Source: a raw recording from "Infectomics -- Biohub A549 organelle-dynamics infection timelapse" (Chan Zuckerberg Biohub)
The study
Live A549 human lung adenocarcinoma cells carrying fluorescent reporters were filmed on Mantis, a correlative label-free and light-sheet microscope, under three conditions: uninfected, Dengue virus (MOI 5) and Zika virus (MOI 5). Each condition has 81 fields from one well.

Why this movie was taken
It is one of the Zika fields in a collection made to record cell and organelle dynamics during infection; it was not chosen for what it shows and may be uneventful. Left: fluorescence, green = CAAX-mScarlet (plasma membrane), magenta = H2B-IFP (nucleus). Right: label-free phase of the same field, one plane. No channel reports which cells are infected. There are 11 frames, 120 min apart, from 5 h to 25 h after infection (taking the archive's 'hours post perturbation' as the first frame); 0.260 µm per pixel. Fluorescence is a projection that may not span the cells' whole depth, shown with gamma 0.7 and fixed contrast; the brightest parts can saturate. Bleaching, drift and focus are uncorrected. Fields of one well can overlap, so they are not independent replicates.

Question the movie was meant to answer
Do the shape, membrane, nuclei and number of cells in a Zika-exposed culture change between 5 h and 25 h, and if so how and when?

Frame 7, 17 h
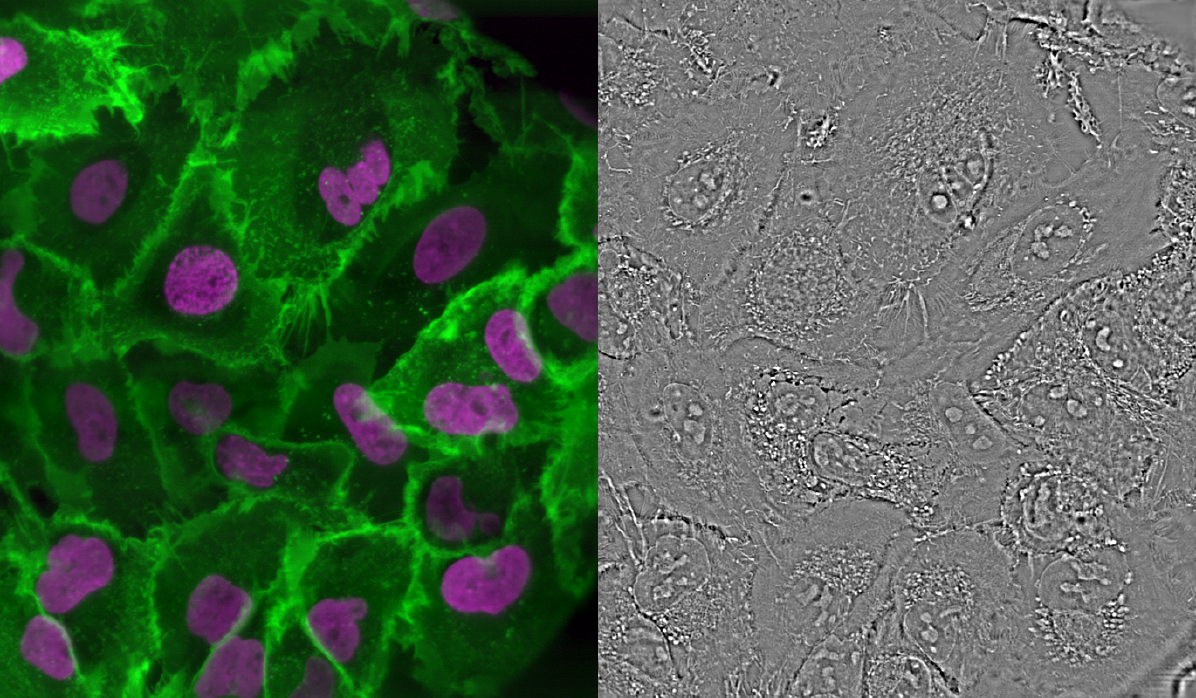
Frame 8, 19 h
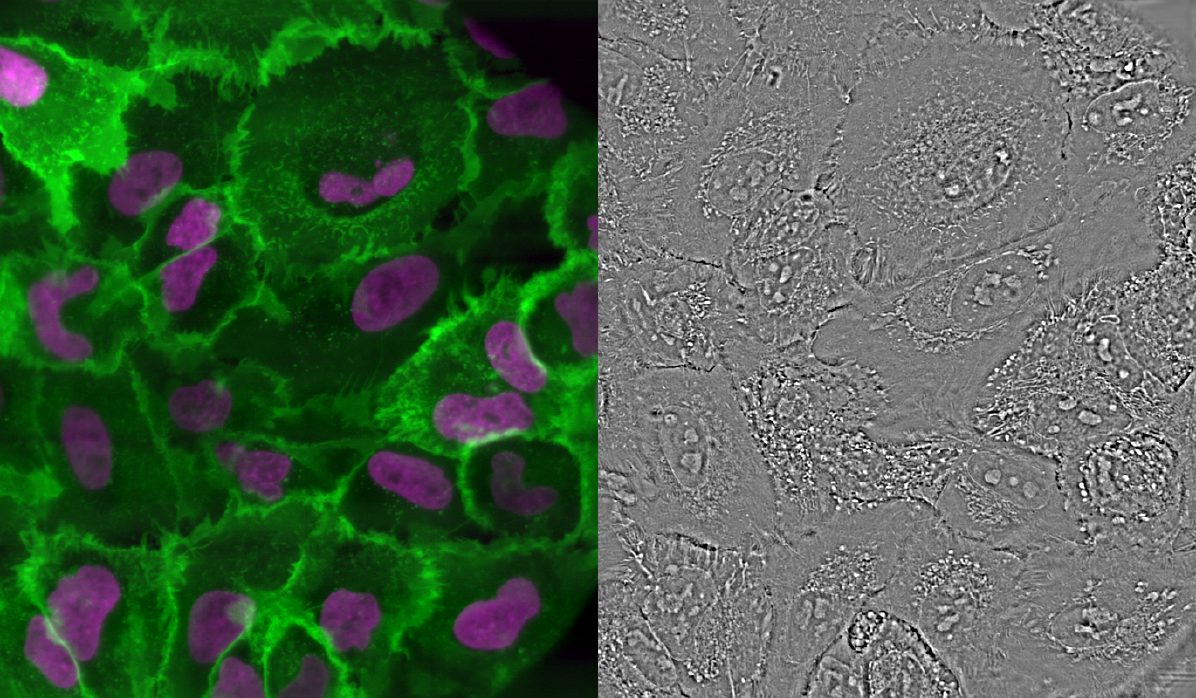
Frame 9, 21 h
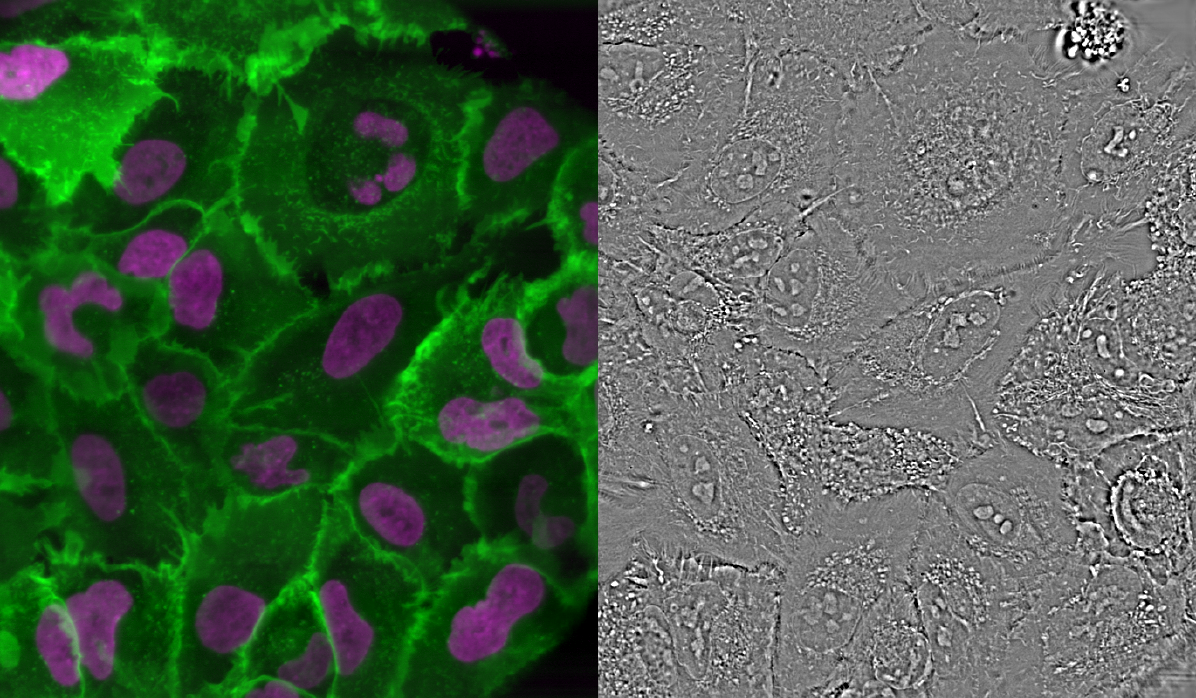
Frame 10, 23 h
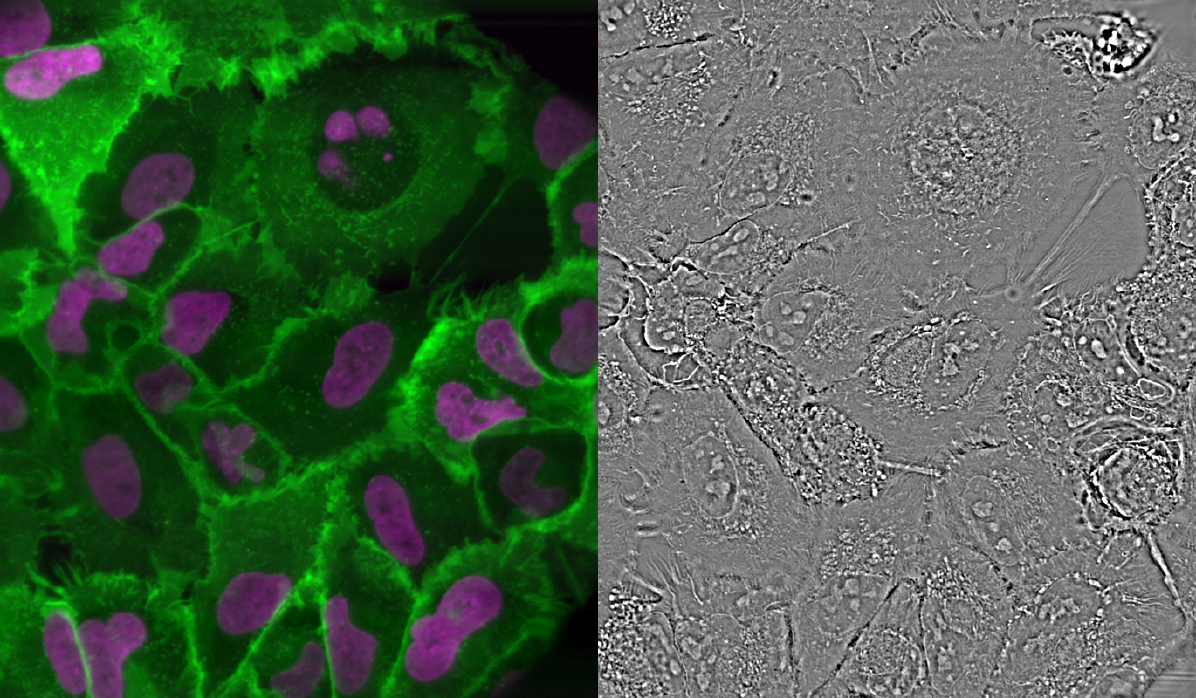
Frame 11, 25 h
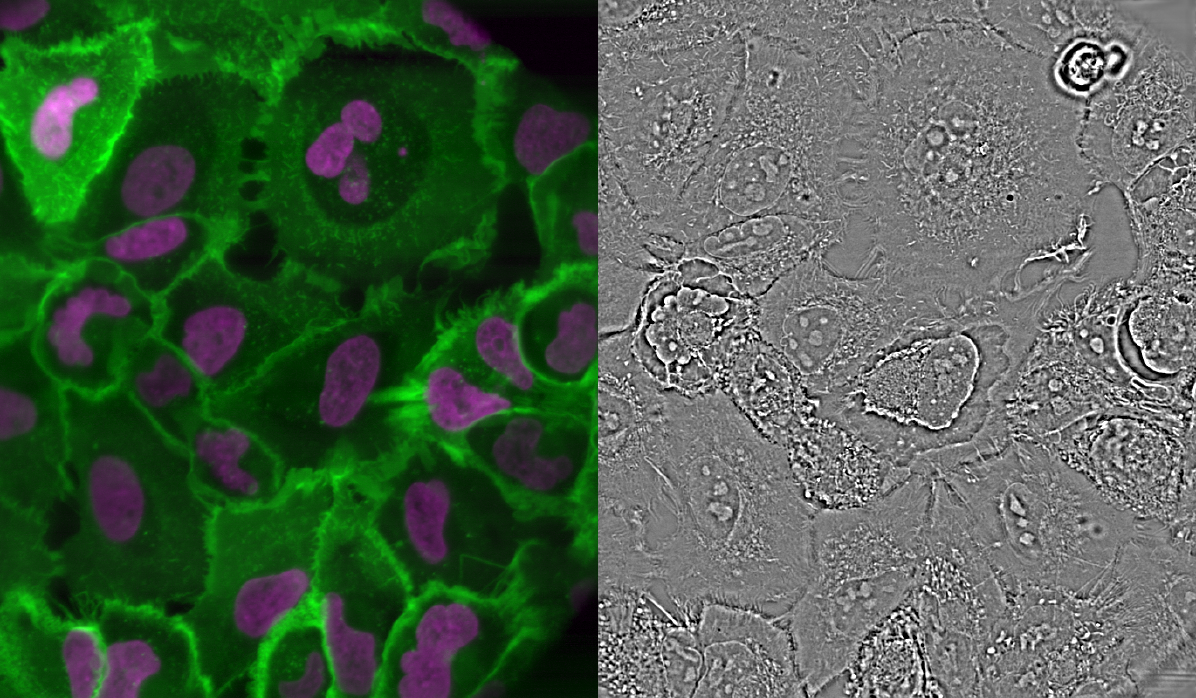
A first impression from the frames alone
Nucleus and finely granular zone become enclosed in one sharp refractile contour while the surrounding lamella stays flat. Seen: the nucleus is smooth and oval at 19 h, a granular zone lies beside it at 21 h, the nuclear face is dented at 23 h, and at 25 h a closed high-contrast contour surrounds nucleus and zone without H2B condensation. Whole-cell rounding would pull in the lamella, so only the perinuclear region seems to be reorganised. Known: Zika replication membranes cluster beside the nucleus, and a microtubule cage around both is reported in A549 cells. Inference: the contour may be that cage, or a steep thickness step around it. A centrosomal pile-up of ordinary organelles remains possible.

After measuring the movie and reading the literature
Nucleus and neighbouring organelles become sharply outlined together
In one Zika-exposed lung cancer cell, the nucleus and a round granular patch beside it become enclosed in one sharp outline by 25 hours while the thin outer part of the cell appears to stay spread; a viral factory is a likely reason, but no test for infection was possible.

First, what is missing: no viral, tubulin, vimentin or ER stain, no height measurement and no later frames exist here, so infection, cause and mechanism are untested. The field-wide contour measure also came out against Zika specificity: only the main field exceeds the controls.

The observation itself holds in the one cell named. A fine-granular patch lies beside a smooth nucleus at 21 h, is rimmed by coarser granules at 23 h next to a slight dent, and at 25 h is enclosed with the nucleus in one sharp outline. The phase step is 134-135 grey levels, against 41-48 from 17 to 23 h. The nucleus shrinks slowly without H2B brightening, and nucleoli stay in focus.

The likeliest biology is a viral factory. Zika-infected cells gather rearranged ER into one body beside a hollowed nucleus: 79% of infected SNB19 cells at 24 h; in A549 about 80% have one-sided replication vesicles by 24 h, with vimentin and microtubule cages described. Two neighbours of the target have C-shaped nuclei wrapped round granular bodies, one with a sharp inner contour, and one cell in another Zika field looks similar. That is 4 cells, 3 in one field, chosen by eye; 0 of 2 uninfected and 0 of 1 Dengue fields gave a match, but another Zika field gave none either.

Evidence against must be weighed. The target's dent is slight (solidity never below 0.969). The outer cytoplasm did not become smoother (28.4, 26.4, 30.4), although the body inside gained contrast (31.2 to 40.8). The outline lacks a CAAX ridge, but so does a dividing Dengue-well cell with a contour nearly as strong (1.08 against 1.04), so the outline may still be the edge of a rising cell body. Ordinary retraction is therefore a serious rival.

Processing: the phase image is one plane of a reconstruction that turns steep height changes into bright and dark lines, so it may exaggerate a gentle shoulder and could make a closed line where the plane cuts it. It is unlikely to create the change alone, because neighbours in the same frame keep their appearance. The CAAX projection may miss part of the depth, so a thin wall could be hidden; gamma and fixed contrast affect display, not the before-after comparison.

The cage reading is not tested. Nearest known is PMC8699624, with PMC13288479 for A549; what is left is a label-free view of the outline appearing in one cell. The record does not mention it.

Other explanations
1. Ordinary partial retraction or early rounding, cell body raised with a flat lamella left behind (about 33%). For: dividing cells in Dengue (003004, frame 9, score 120, CAAX 1.08) and uninfected wells (003001, frame 10) show strong body contours without a CAAX ridge at 1 of these; the target's outline could be followed by rounding after the movie ends. Against: nucleus is interphase-like and cell margin still spread in CAAX.
2. Early paraptosis-like change, with a low-index gap or vacuole round the perinuclear body (about 10%). For: gap and walls in the left neighbour and in the 002008 cell. Against in the target: no discrete vacuoles, outer texture not reduced.
3. Literal microtubule or vimentin cage as the optical contour (about 3%); a cage may exist but is not tested.
4. Single-plane focus artefact alone (about 4%); neighbours stay in focus, local height is untested.
A centrosomal pile-up of ordinary organelles in an uninfected cell could replace the viroplasm in the lead explanation.

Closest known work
PMC8699624 (passages opened), nearest: Zika viroplasm beside a bean-shaped nucleus by 24 h, microtubules around it. Differs: immunofluorescence in SNB19, no phase contour in the passages read.
PMC13288479 (passages opened): Zika in A549; one-sided replication vesicles, vimentin cage by 30 h, microtubule cage around vesicles and nucleus. Differs: fixed and stained.
PMC10754076 (passages opened): live ER convergence into perinuclear compartments of 50-300 µm².
PMC12968617 (passages opened): vimentin cage in Dengue and Zika.
PMC6971992 and PMC7508361, passages opened: cite Monel 2017 for ER-derived vacuoles and paraptosis-like death; Monel 2017 not opened.
PMC6249643 (not opened; listing): label-free holo-tomography of other viruses.
Left as new: only the label-free, live view of the outline appearing within one 2 h interval in one cell; not its cause.

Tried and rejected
Contour score round every nucleus in six movies (981 nucleus-frames): the target ranks second, but first is a vacuolated Dengue-well cell, and cell edges, dead and dividing cells also score high.
Gate added in this check (score above 75, more than 70% of directions, CAAX ratio below 1.25), nucleus-frames at 21-25 h: main 10/66, Zika 2/49 and 2/46, uninfected 1/55 and 2/50, Dengue 2/40. Above 90: 7/66; 1/49, 0/46; 0/55, 1/50; 2/40. The excess is in the main field only, and repeats few cells; the other two Zika fields do not exceed controls, so the gate does not support Zika specificity. No p-value.
By eye, gated hits at 21-25 h: contoured bodies in 3 cells of main and 1 of 002008; one more in main looks like an outer edge; the rest in 008005 are dividing or dead-looking; the 3 uninfected hits are a dividing cell, a partial arc at one nucleus and a bright compact nucleus at a cell edge; the 2 Dengue hits are a dividing and a vacuolated cell.
Nuclear solidity below 0.93 at 23-25 h: Zika 17/43, 13/35, 1/32; uninfected 8/40, 0/32; Dengue 5/28: inconsistent and segmentation-prone.
Edge-component listing: dominated by cell margins. Track before frame 7: unreliable, not used. Emptying of the outer zone: rejected.
Correction to the first version: the uninfected count is 0 of 2 with a match.

